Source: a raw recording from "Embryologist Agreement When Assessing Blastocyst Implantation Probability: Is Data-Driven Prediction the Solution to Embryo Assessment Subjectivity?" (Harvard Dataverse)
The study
Embryologists and a data-driven model graded time-lapse videos of human IVF embryos for implantation probability, to examine how subjective embryo assessment is. There are no treatment or control groups.

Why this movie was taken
It is one recording of many, collected as material for grading and not chosen for any particular event, so it may be uneventful. It shows one living human embryo in a round culture microwell of a time-lapse incubator (EmbryoScope-type, inferred from the image layout). Grey is label-free transmitted light at a single focal plane, so parts of the embryo may be out of focus; the large ring is the wall of the well. There are 479 frames, about 15 min apart with slightly uneven spacing, from 0.3 h to 119.8 h on the instrument's clock (frame 100 = 25.1 h, 200 = 50.1 h, 300 = 75.1 h, 400 = 100.1 h). Clock zero is not stated (inferred: insemination). No stimulus or treatment is recorded; insemination method, culture conditions and pixel size are unknown. The movie was made from a compressed MP4, shrunk from 500 to 360 px, with corner labels blanked, one fixed contrast and no registration. Abrupt whole-field changes of position, focus or brightness are probably from the instrument or dish handling.

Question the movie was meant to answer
How does this embryo's appearance change over about five days in culture, when does each change occur, and what could an observer use to grade it?

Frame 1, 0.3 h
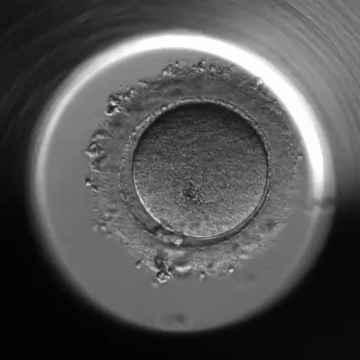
The system is a single human egg, probably just inseminated, sitting in its glycoprotein coat. The zona pellucida forms the broad grey halo, and remnants of cumulus and corona cells cling to its ragged outer edge. A narrow, granular perivitelline space separates it from the egg. Small rounded bodies lie in that space on the egg's lower side, most likely the first polar body, perhaps fragmented, which would mean the egg had completed meiosis I and arrested at metaphase II.

Normally sperm-triggered calcium oscillations release that arrest, a second polar body is expelled, and two pronuclei form, migrate together and break down before the first cleavage. The early divisions run largely on maternal RNA and protein. The embryo's own genome takes over mainly around the four- to eight-cell stage, followed by compaction and blastocyst formation. The recording tests how far this embryo gets, and when, which is what graders score.

At present the egg is a single, round, undivided cell with finely granular cytoplasm and no visible pronuclei, as expected so early, so fertilization cannot be judged yet. A dark, coarse off-centre patch is probably clustered organelles or a refractile inclusion. Having so few surrounding cells this early suggests stripping for ICSI, but that is a guess.

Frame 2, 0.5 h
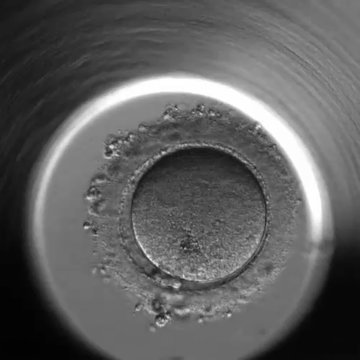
The egg remains a single undivided cell with no pronuclei and no new body pinched off into the perivitelline space, so nothing yet shows that it has left meiotic arrest. That is no sign of failure at this hour: in other ICSI time-lapse work the second polar body usually emerges a few hours after sperm injection, and pronuclei appear later still. If a sperm is inside, calcium signalling and cortical granule release could already be under way, but neither can be seen in transmitted light.

The egg, zona, attached cells and probable polar body fragments moved together with the well, so that displacement is instrumental. The dark cytoplasmic patch alone sits slightly closer to the egg's lower edge and looks flatter. Organelles may be drifting in the cytoplasm, but a small focus change or slight turning of the egg could look the same, and one interval cannot separate these.

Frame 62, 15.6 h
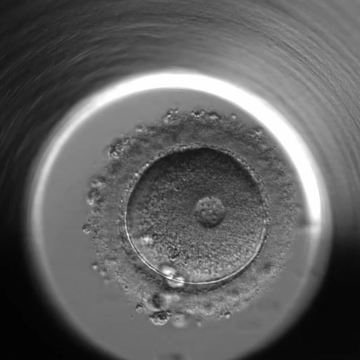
The egg has left meiotic arrest and entered interphase, building a nuclear envelope around decondensed chromatin. Meiotic exit shows first. Between 3.0 and 3.5 h a pale, rounded body emerges at the egg's lower-left edge, close to the probable first polar body remnants. It is most likely the second polar body; in one ICSI series extrusion came around 3.6 to 4.0 h after time-lapse culture began (PMC11989818). It then seems to settle over the egg as a blurred spot, while the coarse patch's granules stream toward that side by about 5.5 h, favouring cytoplasmic rearrangement.

The egg's diameter shrinks by about 3.5% by 3.0 h, then swells by about 6% between 7 and 15.6 h, narrowing the perivitelline gap. A cortical contraction and later fluid uptake would fit.

A pronucleus is faint by about 7.5 to 8 h, better defined by 10.6 h and sharp by 13.1 h. Dark dots inside it are nucleolar precursor bodies, scattered rather than lined up. It moves toward the egg's centre, its offset roughly halving between 10 and 15.6 h; in human zygotes microtubules and dynein drive this.

Only one pronucleus is resolved. A second may overlap it or lie outside the focal plane, so normal two-pronuclear fertilization is unproven and parthenogenetic activation remains possible. DNA replication is probably under way but invisible here.

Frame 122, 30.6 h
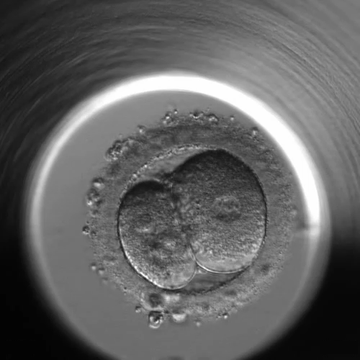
The embryo has completed its first mitosis and re-entered interphase as two cells. The pronucleus persists at 22.1 h, fades at 22.6 h and is gone by 23.1 h, as expected when CDK1-cyclin B dismantles the envelope for spindle assembly. By then the granular patch has largely dispersed and the egg has shrunk slightly from the zona. The furrow is open at 25.1 h, and by 25.3 h cytokinesis, normally driven by an actomyosin ring, has produced two unequal blastomeres already pressed together along a flat contact. Between about 27.6 and 29.1 h the cells shift around each other, turning that contact plane, probably through cortical tension and adhesion as they settle.

At 30.6 h the larger cell shows a round nucleus with dark nucleolar dots. The smaller has at least two rounded pale areas. One with dark dots, seen at 27.1 h, looks nuclear; the rest could be extra nuclei, vacuoles or out-of-focus structures, and one pale spot on that side was present before cleavage. Unequal size and possible multinucleation would both lower a grade. A small body at the cleft at 28.1 h, probably a fragment or polar body, is no longer distinct.

No second pronucleus was ever resolved, and cleavage alone does not prove fertilization, since activated eggs can also divide.

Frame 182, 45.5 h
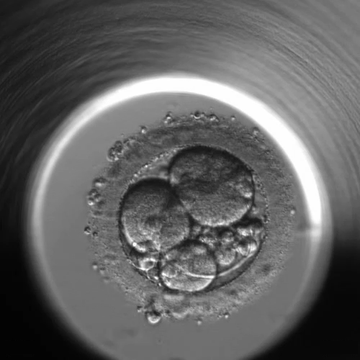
The embryo has gone through a disorderly second round of division, losing much cytoplasm as fragments. The larger blastomere's nucleus is still hazily visible at 34.1 h and gone by 34.3 h as the cell rounds up, consistent with mitotic entry. By 36.3 h it has cleaved cleanly into two, giving three cells. The smaller cell is still undivided then with its pale bodies, so the two cells are out of step, or those bodies are vacuoles.

Fragmentation starts within minutes of that cleavage. At 36.5 h blebs erupt along the outer side of the new furrow. At 36.8 h another rounded cell body lies across the smaller blastomere, probably its daughter, making four or five bodies. By 37.3 h the lower daughter of the larger cell holds many rounded bodies, and by 38.0 h fragments fill that side. Yet by 38.5 h only three main blastomeres are distinct. Some daughter cytoplasm has evidently broken up, though a faint boundary across the left cell may be a hidden fourth. Failed or unstable cytokinesis, with or without spindle errors, fits this timing; abnormal cytokinesis is one proposed origin of fragments (PMC11092204). Apoptosis is another possibility.

From 40.5 to 45.5 h, cell number holds while cells round up and fragments settle into pockets. No nucleus is clearly resolved. Substantial fragmentation and uneven cells would lower the grade, though fragmented embryos can continue developing.

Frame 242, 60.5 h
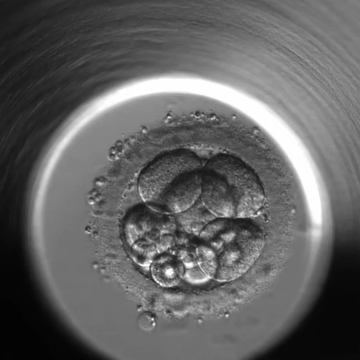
The embryo has gone through a third, staggered round of division, so its cell cycle is still running despite the earlier fragmentation. The blastomeres barely change until about 48 h. The changes then come in steps. From about 50.3 h a substantial cell takes over the fragment pocket on the right. At 51.3 h the upper mass is cut by new boundaries and soon resolves into smaller cells. The large left cell rounds up by about 52 h, as cells do on entering mitosis, and cleaves between 53.3 and 53.5 h, one daughter moving to the top and the other apparently becoming the cell overlapped there. Finally, between about 55.2 and 56.0 h, a round cell at the bottom loses its outline amid new fragments, either dividing or breaking up. Such asynchrony is common at this stage, though the upper cells' exact parentage is unresolved.

From 58.0 to 60.5 h the arrangement holds, consistent with interphase. About five or six substantial cells are visible; a single plane makes the count uncertain. Fragments now lie mostly among the lower cells. Those once on the right were displaced, hidden or taken up, and the pale rounded bodies within the lower cells could be vacuoles, nuclei or such fragments.

Embryonic genome activation normally begins in earnest around now, but cannot be seen here. Continued cleavage favours the grade; unevenness and fragments count against it.

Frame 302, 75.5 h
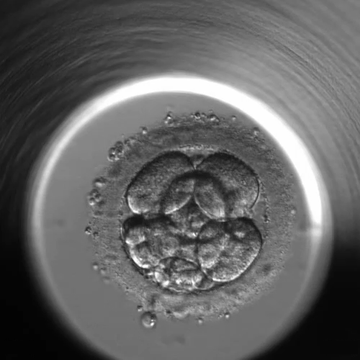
The embryo's cleavage has slowed or stalled. Over 15 h, the two upper blastomeres, the cell overlapped by them and the large lower-right cell remain identifiable, with no clear division. By about 70 h, many well-developing human embryos have reached around eight cells; this one still shows only about five or six substantial cells, though overlap could hide a division. An oblique boundary across the lower-right cell, clearest from 68.0 h, may be such a division or just an overlying cell.

The fragmented side remains restless. A round refractile body at the lower edge is gone by 63.0 h, a larger rounded body there loses its outline by 68.0 h, and from 70.5 h small pieces lie flattened against the zona. Anucleate fragments could deform, break up or fuse with cells; lysis is also possible. The lower-left cell becomes harder to delimit.

The upper-left cell shifts outward and flattens against the zona, but crisp boundaries argue against compaction. Checkpoint delay, chromosome errors or faltering genome activation could explain the pause, which lowers the grade without proving permanent arrest.

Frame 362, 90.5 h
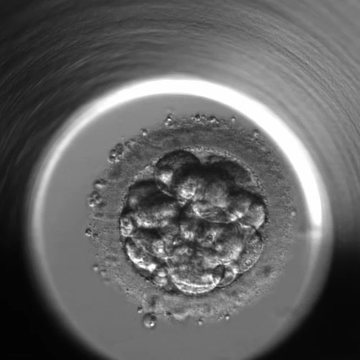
The embryo has resumed dividing, so the earlier pause was a long interphase or a checkpoint delay, not permanent arrest. By 78.0 h both upper blastomeres have apparently cleaved, each leaving a smaller rounded cell at its side, and the overlapped central cell has lost its simple outline. By 80.5 h the lower-right mass has separated into two cells. This near-synchronous burst resembles a fourth round of cleavage.

Further small rounded cells appear centrally and to the upper left by 85.5 h, giving roughly a dozen or more cell-sized bodies. Some may be fragments, including the sharply outlined oval body at lower left at 85.5 to 88.0 h.

By 90.5 h, boundaries among the lower central cells are harder to follow. That could be early compaction, in which E-cadherin adhesion and cortical actomyosin tension flatten cells together, but overlap or focus could also blur them. The outer cells still bulge separately, so compaction is incomplete at most. Renewed cleavage suggests that embryonic transcription is working and improves the outlook; uneven cells and fragments still count against it.

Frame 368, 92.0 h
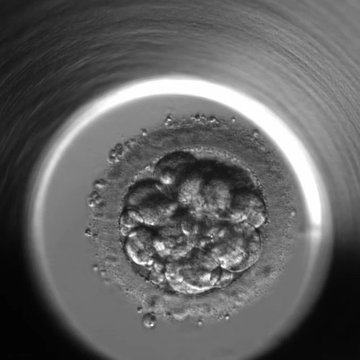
The embryo's cells are actively changing shape and contacts without yet sealing into a compacted morula. The zona and attached cells hold still and stay equally sharp, so most of this movement belongs to the embryo.

The large upper cell's lower edge, which overlapped its neighbour as a clear lens until about 91.0 h, flattens over the next half hour and is no longer distinct by 91.8 h. Above it, two pale lobes become separated by a dark groove. That could be a cleavage furrow, but two already separate cells shifting into view would look similar. The upper-left cell's overlapping lower margin also fades, while the lower-left and lower-right cells become rounder and more sharply outlined.

Changes this fast probably reflect cortical actomyosin contractility and adhesion remodelling, perhaps with mitotic rounding in some cells. Boundaries among the lower cells become easier to follow around 91.3 h and deep outer notches persist, weakening the earlier suggestion of early compaction there. Fragments remain at the margins, so the outlook is little changed.

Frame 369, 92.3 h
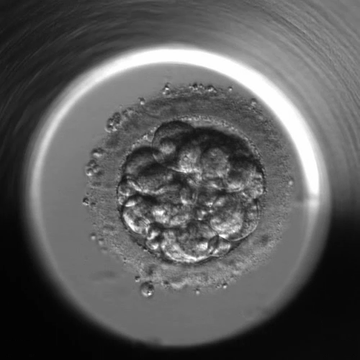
The embryo holds about the same overall form over this quarter-hour and still has not sealed into a compacted morula. Well, zona, attached cells and embryo all shifted together, so the displacement is instrumental, and a small focus change may have come with it.

Within the embryo, the right-hand of the two pale upper lobes now has a rounded, nearly complete outline and small internal dots. This favours two separate bodies over a furrow still closing, though a recently finished division cannot be excluded. The rounded body could be a small blastomere or, less likely, a large nucleus with nucleoli.

The topmost cell's lower edge can again be traced across its upper-left neighbour, so some of the boundary loss I attributed to contact remodelling was probably focus. The small rounded body at the right margin becomes less distinct, while fragments at lower left look rounder. Distinct cell outlines and outer notches persist, so adhesion has not yet smoothed the surface, and the outlook is unchanged.

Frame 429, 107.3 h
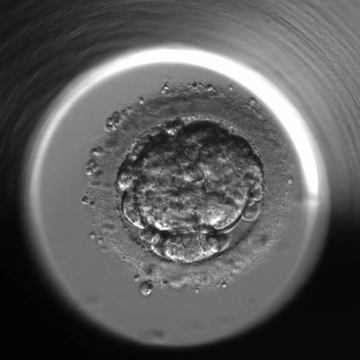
The embryo has compacted into a morula, but only partially: most cells have sealed into one rounded mass while others are left outside. At 94.8 h the cells still bulge separately, and around 95.5 to 95.8 h the broad dark mass at the top separates into distinct rounded cells, a late division or a rounding-up. From about 96.5 to 99.8 h boundaries fade among the upper-right cells and a smooth outer contour forms there. By 102.3 h that side is a continuous mass, and by about 103.5 h the mass spans most of the embryo. Sharp outer edges and an equally sharp zona argue that the lost boundaries are not just defocus.

The cells left behind on the left fare differently. Between about 100.5 and 103 h they break into small rounded blebs and fragments, which then lie flattened against the zona; lysis, apoptosis or failed division could do this. A large granular cell, or group of cells, also remains excluded below, and by 107.3 h the mass has pulled away from the zona at lower right.

In mouse and human embryos, rising cortical actomyosin tension, with E-cadherin holding the contacts, drives such flattening. Excluded cells may have weak contractility or abnormal chromosomes, but neither is testable here. No blastocoel is visible. Compaction improves the outlook. Its lateness, against an average start near 88 h even in embryos that exclude cells (PMC9883889), and the excluded material would lower the grade.

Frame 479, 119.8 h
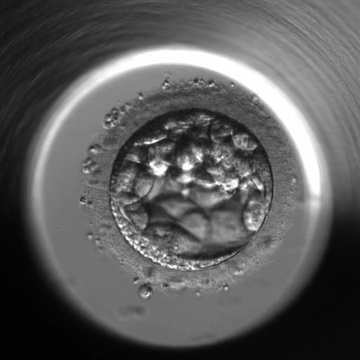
The embryo has become a blastocyst, which implies that its outer cells now form a sealed, pumping epithelium. Pale spaces open between cells on the right by 111.5 h and merge into a broad cavity there by 113.0 h, with the embryo's outline already about 5% wider than at 107.3 h. Between 113.3 and 113.8 h the upper part of that cavity closes as rounded cells occupy it and the outline shrinks by about 2%, leaving a smaller space below. This looks like a brief partial collapse, from a transient leak or contraction, though rearrangement may contribute. The cavity then grows again, spanning much of the lower half by 116.5 h. The embryo widens clearly from about 117 h, ending about 15% wider than at 107.3 h, and presses on the zona, which stretches outward and thins.

In mammalian embryos, Na⁺/K⁺-ATPase drives ions inward, water follows, and tight junctions hold the fluid. The large polygonal outlines across the cavity are probably trophectoderm cells seen face-on, slightly out of focus. The clustered cells above may include the inner cell mass, but its edge is unclear.

The excluded material is flattened into a granular crescent along the lower-left zona, apparently outside the epithelium. Reaching an expanding blastocyst near 120 h greatly improves the grade, despite the poor cleavage history, but proves neither normal fertilization nor normal chromosomes.

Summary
A human egg runs its first divisions mainly on maternal RNA and protein; its own genome then takes over, and adhesion, cortical tension and ion pumping build a blastocyst. Here a probable second polar body emerged at about 3.5 h. A pronucleus was faint by about 8 h, sharp by 13.1 h and gone by 23.1 h. Two unequal cells were present by 25.3 h. The larger cleaved by 36.3 h, but within two hours four or five cell bodies had become three main cells and many fragments. A staggered round from about 50 to 56 h gave about five or six. Cell number then barely changed until a burst of cleavage from 76.8 to 79.5 h, reaching roughly a dozen cell-sized bodies by 85.5 h. Boundaries sealed from about 96.5 to 103.5 h, forming a morula, while cells left outside broke into fragments. A cavity opened by 113.0 h, partly collapsed by 113.8 h and regrew, and by 119.8 h an expanding blastocyst pressed on the zona. Pumping, adhesion and genome activation are inferred from other work; the movie shows only their likely consequences.

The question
The movie answers this partly. The timing of the main stages is clear: probable polar body (3.5 h), pronucleus (sharp at 13.1 h), two cells (25.3 h), three cells and fragmentation (36.3 to 38.5 h), third round (50 to 56 h), slow interval (56 to 76.8 h), renewed division (76.8 to 79.5 h), partial compaction (96.5 to 107.3 h) and blastocyst (113.0 to 119.8 h). An observer could mark down unequal cells, possible multinucleation, fragmentation, slow cleavage, late compaction and excluded material, and mark up recovery to an expanding cavity by day five. Less clear are exact cell numbers, fertilization status and the quality of the inner cell mass and trophectoderm, because one focal plane hides overlapping cells. Implantation and chromosome content cannot be judged.

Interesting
First, only one pronucleus was resolved, yet a probable second polar body was shed and a blastocyst formed. A second pronucleus was probably hidden, but parthenogenetic activation or one pronucleus enclosing both genomes would also fit; all of these are recognised for single-pronucleus zygotes (PMC13731786). Confidence is low. Multi-plane imaging at 10 to 20 h, or parental SNP genotyping of a biopsy, would separate these.

Second, cleavage slowed for about 20 h after 56 h, then resumed nearly synchronously. This could reflect a checkpoint delay or late genome activation. I am fairly sure of the slowing, though overlap could hide a division, and unsure of the cause. In donated research embryos, nuclear and cell-cycle reporters, with nascent RNA labelling, could test it.

Third, granular material and fragments left out of the morula probably became the crescent along the zona at 119.8 h. Some of these cells broke up only as their neighbours compacted, so the embryo may be shedding fragments or abnormal cells. Exclusion is fairly convincing; the contents are unknown. Tracking from compaction onward, membrane and DNA staining, and separate sequencing of crescent and blastocyst would show whether it holds nuclei and whether their chromosomes differ.

